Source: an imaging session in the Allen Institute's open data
# During monotonous running, visual cortex drifts into a second pattern, and a brief interruption knocks it out

A mouse ran for about twenty minutes beside a pattern of bars that slid past at the pace of her own steps. Her speed stayed high and her pupil stayed wide. Her visual cortex was less steady. Twelve times, for up to half a minute, one set of neurons tripled its activity while another fell quiet, in two visual areas at once. These episodes arose with no evident trigger, and a disturbance of the scene lasting a third of a second was enough to end them.

The disturbances were there for another purpose: to test whether cortex signals the difference between the motion an animal expects and the motion it sees. Their immediate effects turned out to be largely explained by what each cell likes to see. Their lasting effect on the circuit is the surprise of this session.

## The circuit and the experiment

Primary visual cortex (V1) receives the eye's signal through the thalamus and exchanges it with the neighbouring lateromedial area (LM). Both also receive information about the animal's own movement.

This head-fixed adult female expressed a calcium indicator in the cell bodies of excitatory and inhibitory neurons alike, so the two classes cannot be told apart. The recording followed 1,075 V1 cells and 872 LM cells for 72 minutes, about eleven times a second. Activity is given as the percentage rise of a cell's fluorescence over its baseline (ΔF/F).

Each area was sampled near 60, 200, 320 and 400 µm deep. The top planes were already full of cell bodies, those at 200 µm held small, crowded cells, and those at 320 µm held the largest. The planes may therefore lie deeper than the numbers suggest, with 320 µm perhaps in upper layer 5. The V1 and LM patches looked at parts of the screen roughly 25° apart.

For 26 minutes the wheel drove a vertical grating. The mouse ran for 82% of that time, typically at 28 cm/s, which moved about four bars past each point every second. On 140 occasions the flow was interrupted for 0.35 s: the grating halted, went blank, or turned by 45° or 90° and drifted at a fixed two bars per second. Later she saw 32 more interruptions during a playback of flow that she did not control. Flashed gratings, small patches and a movie filled the rest of the session. There was no task or reward.

## 1. Two groups of cells trade places across V1 and LM

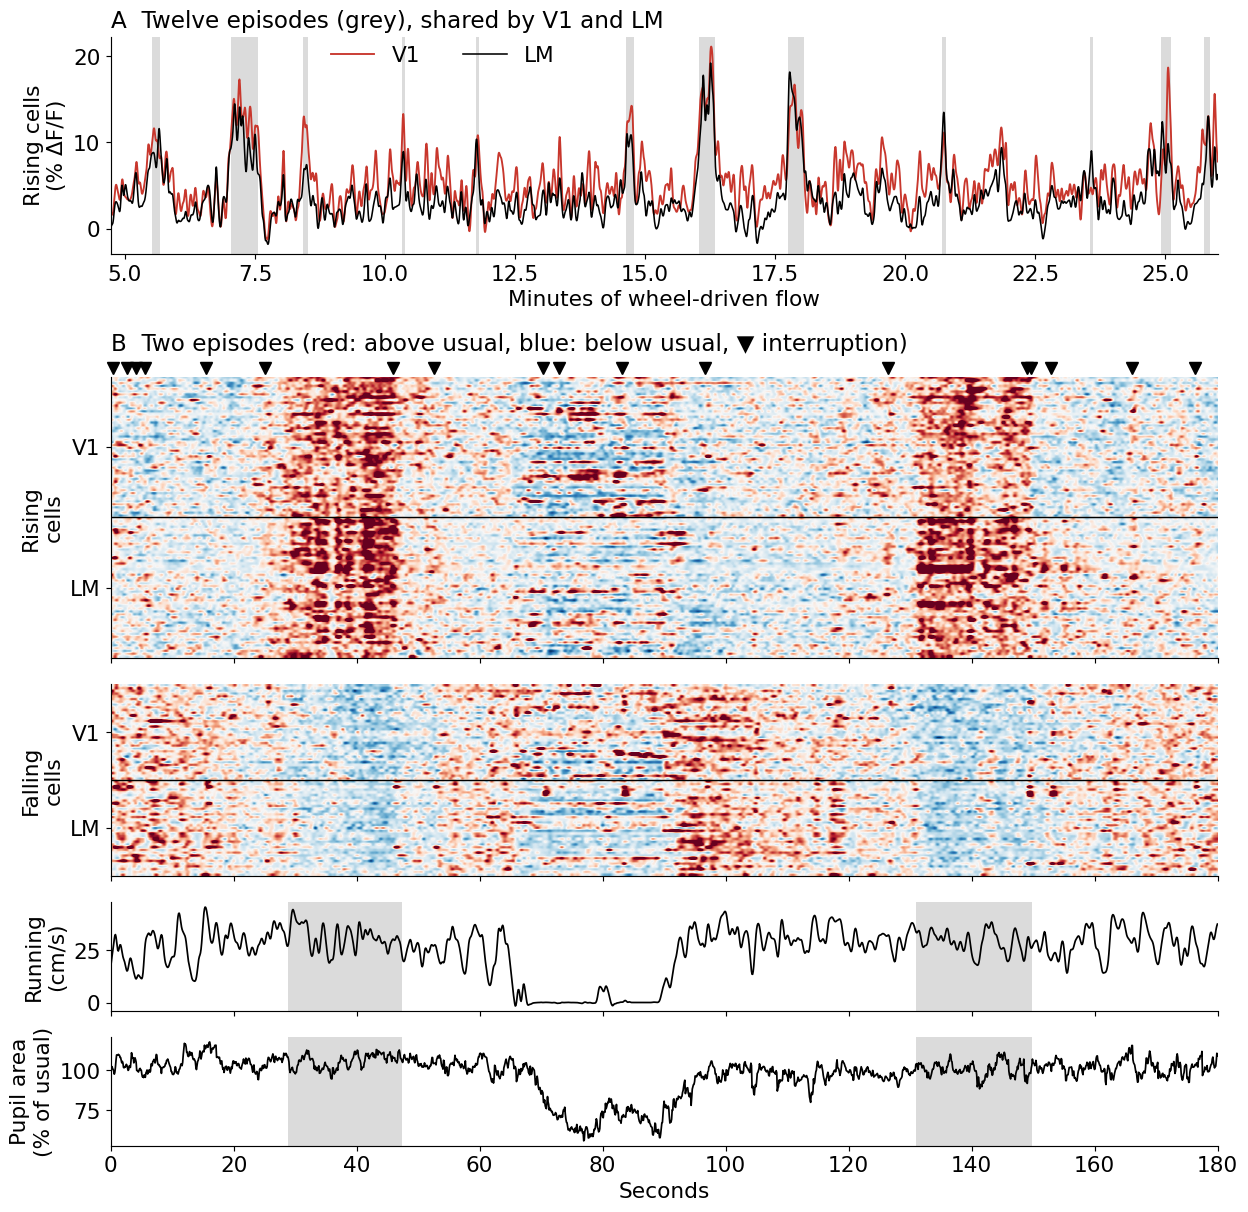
The twelve episodes lasted 3 to 32 s, with a median of 8 s, and took up 10% of the running time in wheel-driven flow. During them 241 cells (12%) rose, on average from 3.9% to 11.3% ΔF/F. Another 124 cells (6%) fell from 5.4% to about zero. By chance, about two cells would have qualified. The lower panels show the most strongly affected cells. Mean activity across the whole population changed little, so an episode mainly changes which cells are active.

The two areas moved together. The pattern emerged separately in V1 and in LM, and its two time courses correlated at 0.86. The same cells took part each time: their contributions in the first and second halves of the run correlated at 0.84. The pattern accounted for about 4% of the variation in the cells' activity during running.

Rising cells were scattered through all depths. Falling cells were concentrated near 320 µm, where they made up 14% of cells, against 4% elsewhere. They were visual neurons: 81% distinguished between grating directions, compared with 68% of cells at the same depths. Among tuned cells, 61% of the rising group preferred near-vertical bars like those on the screen, against 37% of the falling group.

The usual causes of cortical state changes do not account for this, although whisking and posture could not be checked. Running averaged 29 cm/s inside episodes and 28 cm/s outside, and pupil area differed by less than 1%. Eye position and small irregularities in the grating's motion were at most weakly related to the pattern. Nor did episodes resemble rest, as the pause in the middle of the figure shows. Tissue movement is an unlikely cause. The most affected cells showed distinct calcium transients and brightened by 8%, while the tissue around them changed by less than 1%.

Behaviour did differ in one small way. Moment-to-moment fluctuations in running speed were 17% smaller during episodes, so running and flow were then somewhat more even. Nothing comparable appeared while the mouse ran in front of flashed gratings. The pattern surfaced briefly in playback, which held too little running to say whether full episodes require control of the flow.

Episodes are the high end of a continuous fluctuation, and their count ranges from 5 to 14 depending on where the line is drawn. Simple fatigue is an unlikely explanation. Flow-driven cells did lose about half of their activity over the first minute or so of both long runs, but as a group they were as active inside episodes as outside, at 8.7% ΔF/F. My guess at the mechanism is a slow competition between two groups of visual cells. Agreement between two patches that view different places points to a shared input that tips the balance, perhaps from higher-order thalamus or a neuromodulator. Acetylcholine and noradrenaline are known to track the pupil (Reimer and colleagues, 2016), so the steady pupil counts somewhat against those two.

## 2. A third of a second of change knocks the pattern down for several seconds

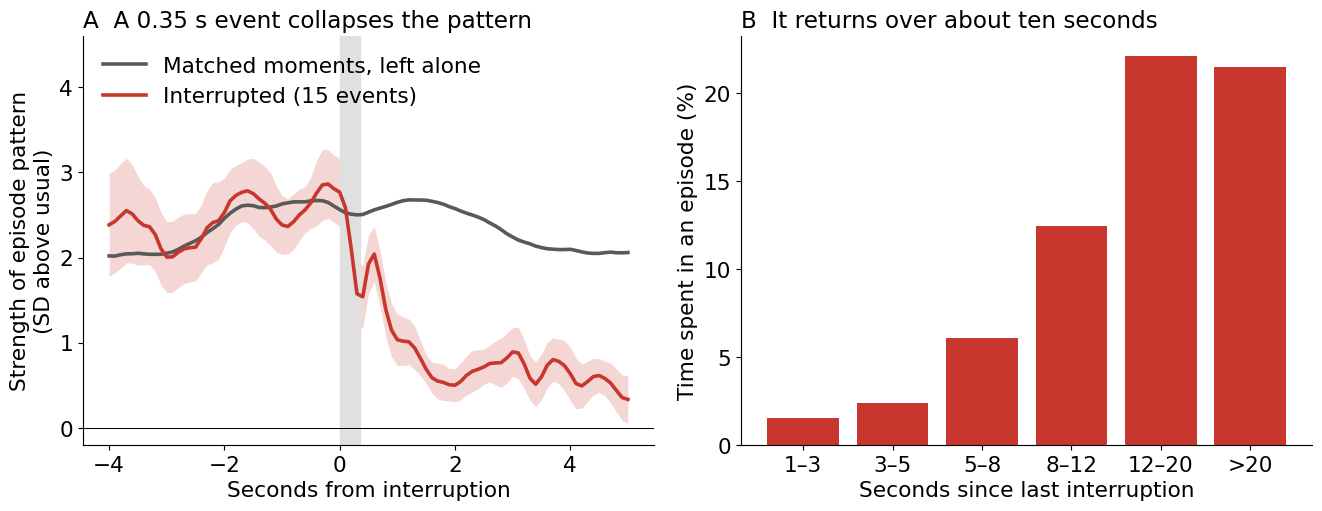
Fifteen interruptions happened to arrive while the episode pattern was elevated. Two to five seconds later it had lost 76% of its strength. At equally elevated moments with no interruption it lost only 16% (p < 0.001). The collapse was nearly as large when no second interruption followed, and as large when the mouse did not slow down. Because the apparatus chose when to interrupt, this is evidence of cause. About half of the episodes ended this way, and the rest faded unaided.

The animal's own rapid eye movements, which also jolt the image, had a weaker and less certain effect. The pattern lost about a third of its strength after them, and long episodes ran through several.

The rising cells were pushed down by interruptions in general. Across all interruptions during running they lost about 40% of their activity one to three seconds later, whichever kind it was, and recovered after about five seconds. The whole population showed a milder dip of 17%, present in all eight planes. Its estimated firing fell by only about half as much, so changes in blood flow may contribute to that figure.

Full episodes took longer to build up again (panel B). They filled 2% of the time one to five seconds after an interruption, and 21% once twelve seconds had passed. Yet they needed no long calm to start. Half began within about six seconds of an interruption, and long quiet spells made an onset no more likely. Those spells mainly let an episode run on.

An interruption therefore outlives its own duration more than tenfold. It might do so by recruiting slow inhibition or by triggering a brief alerting signal, and the session does not show whether the change has to be unexpected. An episode could even be a lapse of attention or a shift in how the bars are perceived. That is speculation, since this mouse reported nothing.

## 3. Each kind of interruption excites its own cells

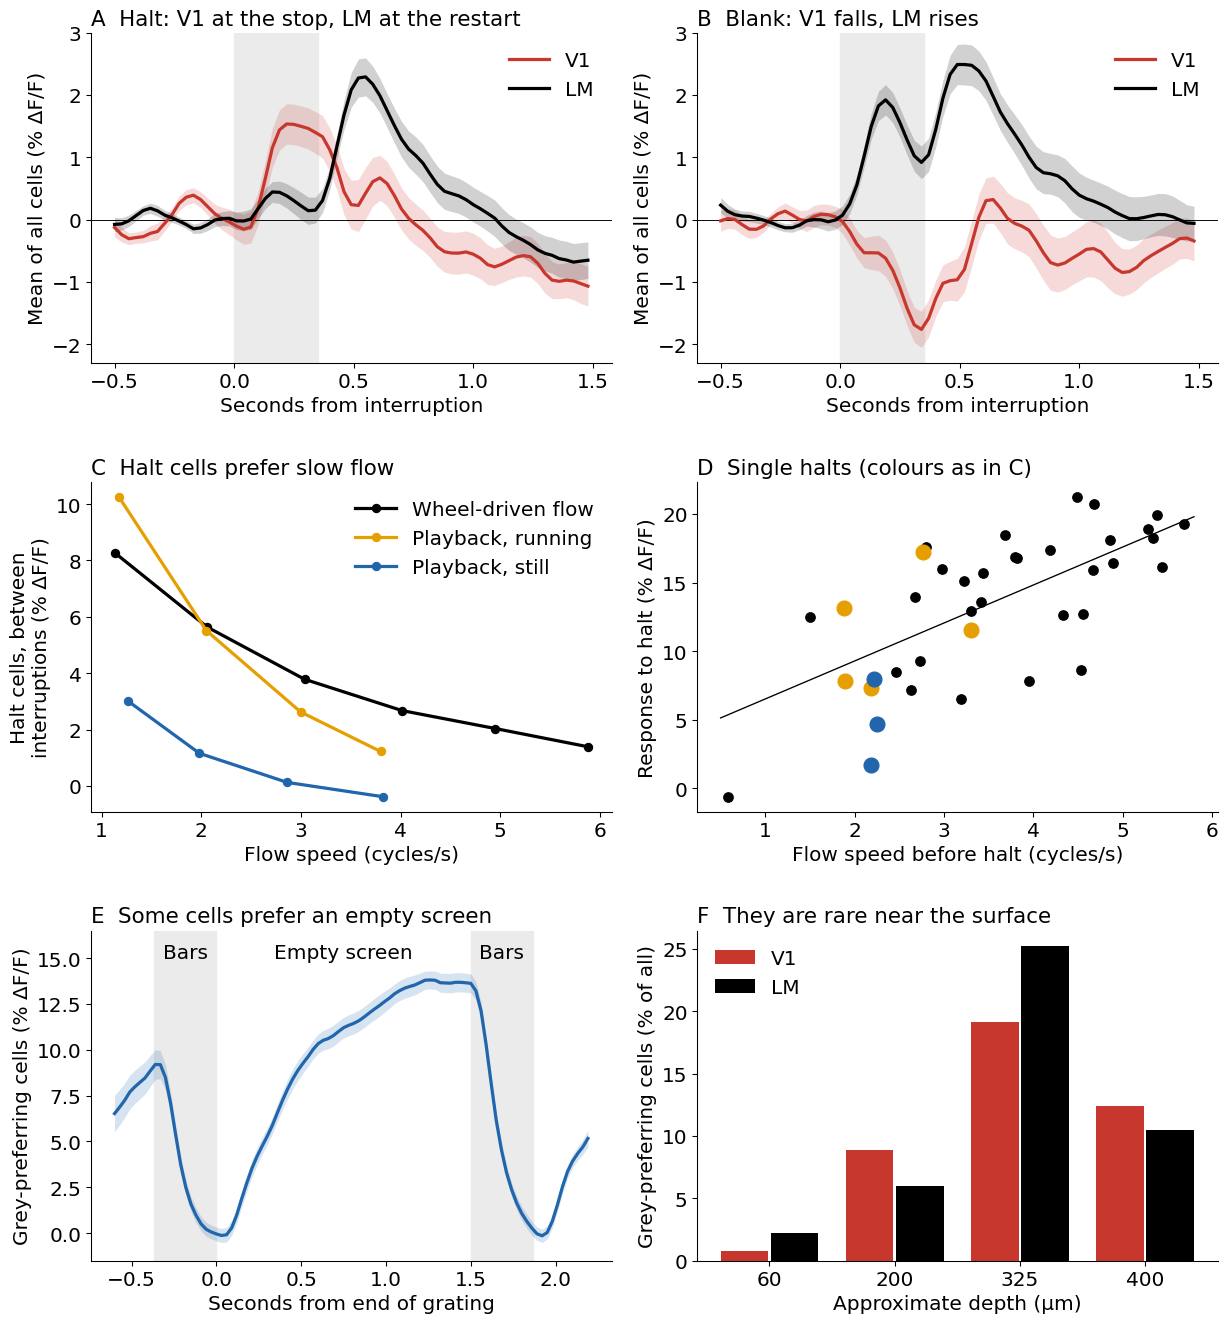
During running, halts excited 15% of cells, blanks 12%, 45° turns 14% and 90° turns 20%. Chance would give about 0.5%. Responses reached half their height in 0.10 to 0.16 s.

Very few cells signalled surprise as such. Of 820 cells excited by any interruption, 542 answered only one kind and just 7 answered all four. The population's response identified the kind of interruption in all 116 running trials, each judged from the others. For turns, it closely resembled the response to the same grating flashed on its own (correlation 0.7).

Suppression was more widely shared. Each kind suppressed 9 to 14% of cells, and 50 cells were suppressed by all four. These were among the busiest cells in ordinary flow, averaging 12% ΔF/F against 1.5% for cells that were never suppressed. Most likely they simply lost the stimulus that had been driving them. Such losses affected 17 to 26% of cells near 320 µm but only 2 to 4% in the top planes.

The two areas parted company (panels A and B). A halt excited 18% of V1 cells and 11% of LM cells. LM as a whole responded mainly when motion resumed, a moment at which the bars also jumped in position. A blank pushed the areas in opposite directions: V1's mean fell by 1.0% ΔF/F while LM's rose by about 1.4%, and LM exceeded V1 on all 30 blanks during running. A minority of strongly excited cells carried that rise. Depth mattered too, since both areas fell near 200 µm and both rose in the top planes. They split most sharply near 320 µm, where V1 fell by 2% and LM rose by 4%.

In playback LM again exceeded V1, on 7 of 8 blanks, but it no longer rose: it fell by 0.5% while V1 fell by 2.4%. Playback came later and had slower flow, so the loss of control is only one possible reason.

LM's response to a blank is thus no simple copy of V1's average output. LM may weight abrupt changes more heavily, or draw on a select group of V1 cells or on the thalamus. With one patch in each area, the difference could also reflect their positions in the visual field.

## 4. Halt cells prefer slow motion, and running amplifies them

A halt during running is the classic test for a prediction error, because the legs promise motion and the eye reports none. Here 292 cells responded, and their response grew with the speed of the flow that was lost (correlation 0.67, panel D).

These cells were also active between interruptions, whenever the flow was slow (panel C). Playback separated the speed of the bars from the speed of the legs. While the mouse ran, the halt cells followed flow speed inversely (correlation −0.76) and showed no reliable relation to running speed (0.17). Whether she ran at all mattered a great deal. Slow flow drove them to 10% ΔF/F during running and to 3% at rest.

Control over the flow added nothing measurable to the halt response. Five halts during running in playback evoked 11% ΔF/F, where wheel-driven halts at the same flow speed predicted 10%. Three playback halts at rest evoked 5%. These few trials leave room for a moderate effect of control.

The simplest account is that a halt hands slow-preferring cells a good stimulus while locomotion has raised their gain. Muzzu and Saleem (2021) reached the same conclusion from electrical recordings in V1, though Vasilevskaya and colleagues (2023) dispute it for the upper layers.

One result favours a real comparison between legs and eye. In playback, cells that rose with faster flow tended to fall with faster running, and the reverse (rank correlation −0.39 across cells). The halt-suppressed cells showed this opposition clearly as a group. Some subtraction may therefore sit on top of the visual tuning.

The depth profile was unexpected. Earlier work places mismatch responses mainly in the upper layers (Jordan and Keller, 2020). Here halts excited 8% of cells in the top planes and 25% near 320 µm. The top planes also responded weakly to ordinary gratings, so this may say more about which cells a full-screen grating reaches than about where errors are computed.

## 5. A deep population prefers an empty screen to vertical bars

Two hundred cells (10%) were more active on a grey screen than during a flashed vertical grating (panels E and F). When the grating disappeared they climbed from zero to 9% ΔF/F in half a second, and to about 14% by a second and a half. The next grating returned them to zero within 0.35 s.

They were nearly absent from the top planes, at 6 of 423 cells, and made up 22% of cells near 320 µm. The group was mixed, and a quarter were excited by some other grating direction. About a third dipped for at least 12 of the 14 directions, compared with 7% of other cells. These resemble the cells known elsewhere as suppressed-by-contrast. Some inhibitory VIP neurons behave this way (Millman and colleagues, 2020), but the identity of these deeper cells is unknown.

The grey-preferring cells supplied much of the response to blanks. They accounted for 69 of the 235 blank-excited cells and responded almost three times as strongly as the rest, 32% against 11% ΔF/F. Release from visually driven inhibition is the probable mechanism. Context also mattered: the whole group rose nearly three times as much when continuous flow went blank as in the same time after a brief flash ended. A rebound from longer inhibition could explain that, and so could a violated expectation.

Activity without a stimulus was therefore partly the inverse of evoked activity. Beyond that, it shared little with visual tuning. In the grey gaps, with population-wide swings set aside, similarly tuned cells fluctuated together only faintly (correlation 0.009, against zero for dissimilar pairs). The session had no long blank period, so slower spontaneous patterns could not be seen.

## 6. The mouse brakes for horizontal bars, hardly for halts

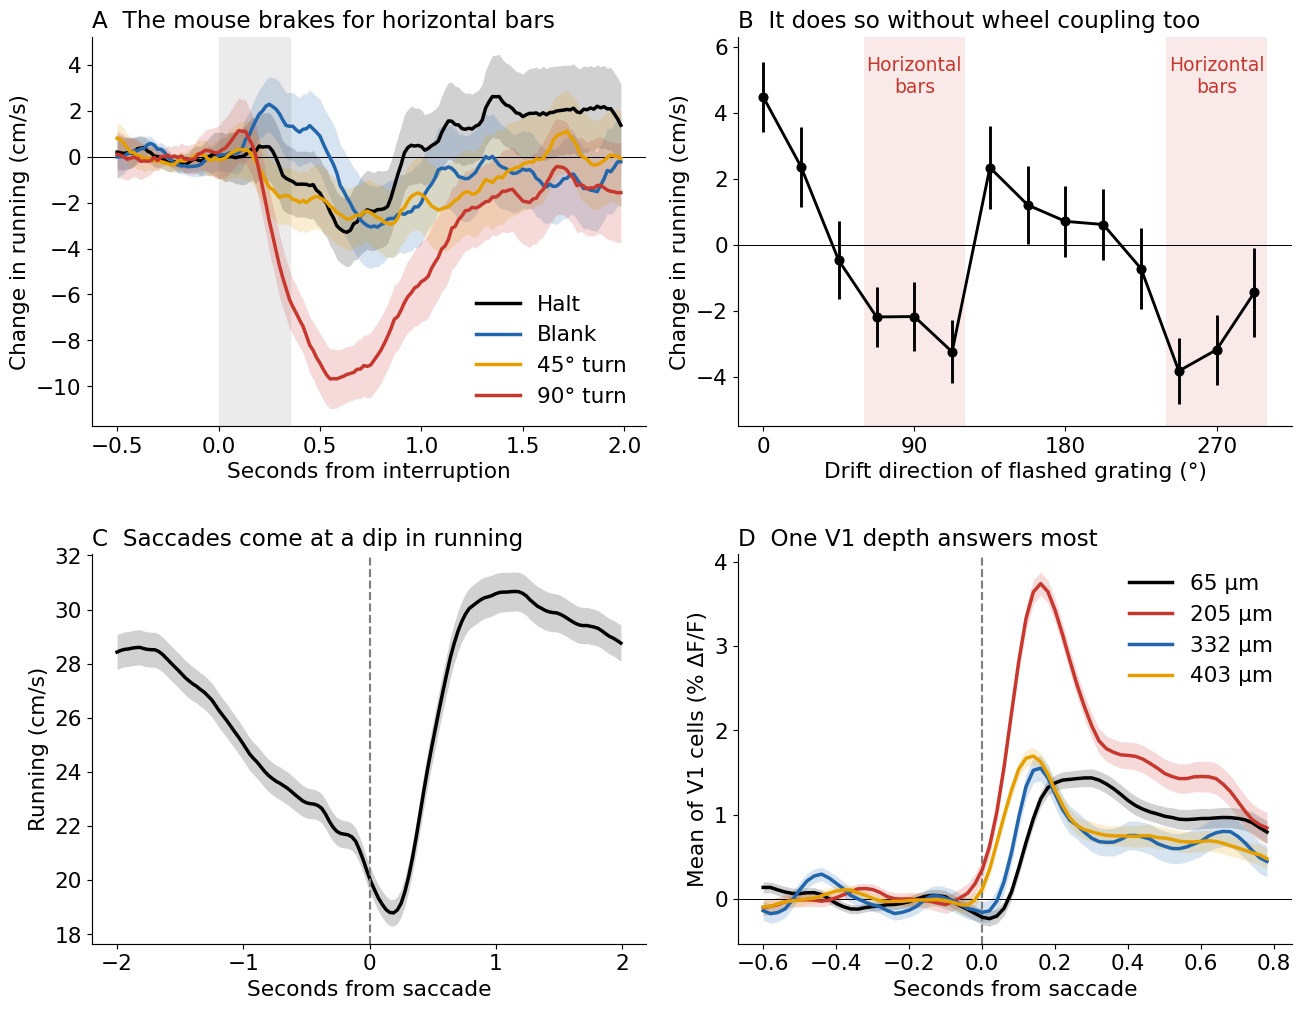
The four interruptions recruited broadly similar numbers of cells, yet only one reliably changed the animal's running. After a 90° turn she slowed on 23 of 25 trials. Braking began at about 0.2 s and took 9.7 cm/s off a speed of 31 cm/s by 0.55 s. Halts, blanks and 45° turns produced dips of about 3 cm/s at their deepest, none reliable on its own.

The stimulus itself explains part of this. When gratings were simply flashed, with no link to the wheel, near-horizontal bars drifting up or down slowed her by 2.7 cm/s. Near-vertical bars sped her up by 1.9 cm/s (panel B). The bias was present before that day's wheel-driven flow began.

Cortex responded about 0.1 s before the legs did, so braking cannot have caused the early neural response. But the size of that response did not predict the size of the braking (correlation −0.09). Across the run the cortical response to the turn weakened, while the braking stayed the same, 8.2 cm/s in the first half and 8.5 cm/s in the second. My guess is a postural reflex to vertical image motion, carried by pathways that need not pass through these cells.

## 7. Eye movements arrive at a dip in running and excite the middle of V1

During running the eye drifted slowly one way and flicked back every few seconds. These return flicks, or saccades, were tied to locomotion. Over the preceding second and a half the mouse slowed from 28 to 20 cm/s, and a second afterwards she was back at 31 cm/s (panel C).

Cortex appeared to anticipate them, with 188 cells changing their activity shortly before the eye moved. Most of that reflected the slowing and the slower flow it produced. Compared with similar slowings that had no saccade, only 20 cells still differed.

After the eye moved, the response was large. Across 195 saccades, 23% of cells were excited and 10% suppressed. Judged on only 30 trials, as the interruptions were, about 14% were excited, so a saccade reached roughly as many cells as a halt. The V1 plane at 205 µm stood out. There 37% of cells were excited, against about a quarter in the deeper planes and 9% in the top one. Its mean response peaked at 0.16 s at more than twice the height seen at any other V1 depth (panel D).

The excited cells kept about 40% of their response during 17 saccades made on a grey screen. V1 is known to combine the retinal sweep of a saccade with a non-visual signal from the pulvinar, a thalamic nucleus (Miura and Scanziani, 2022). Both probably contribute here, though the screen's edges remained visible and could supply part of the residue.

## What this session suggests

Over fractions of a second, these circuits mostly describe the scene. Different cells take up slow motion, a new orientation or an empty screen, and running strengthens the response to slow motion. Over tens of seconds, the same scene, speed and pupil size can go with quite different sets of active neurons, and a brief change of scene can switch them back. That second conclusion rests on twelve episodes in one mouse. If it holds in others, the spacing of such events shapes the background against which each one is received.

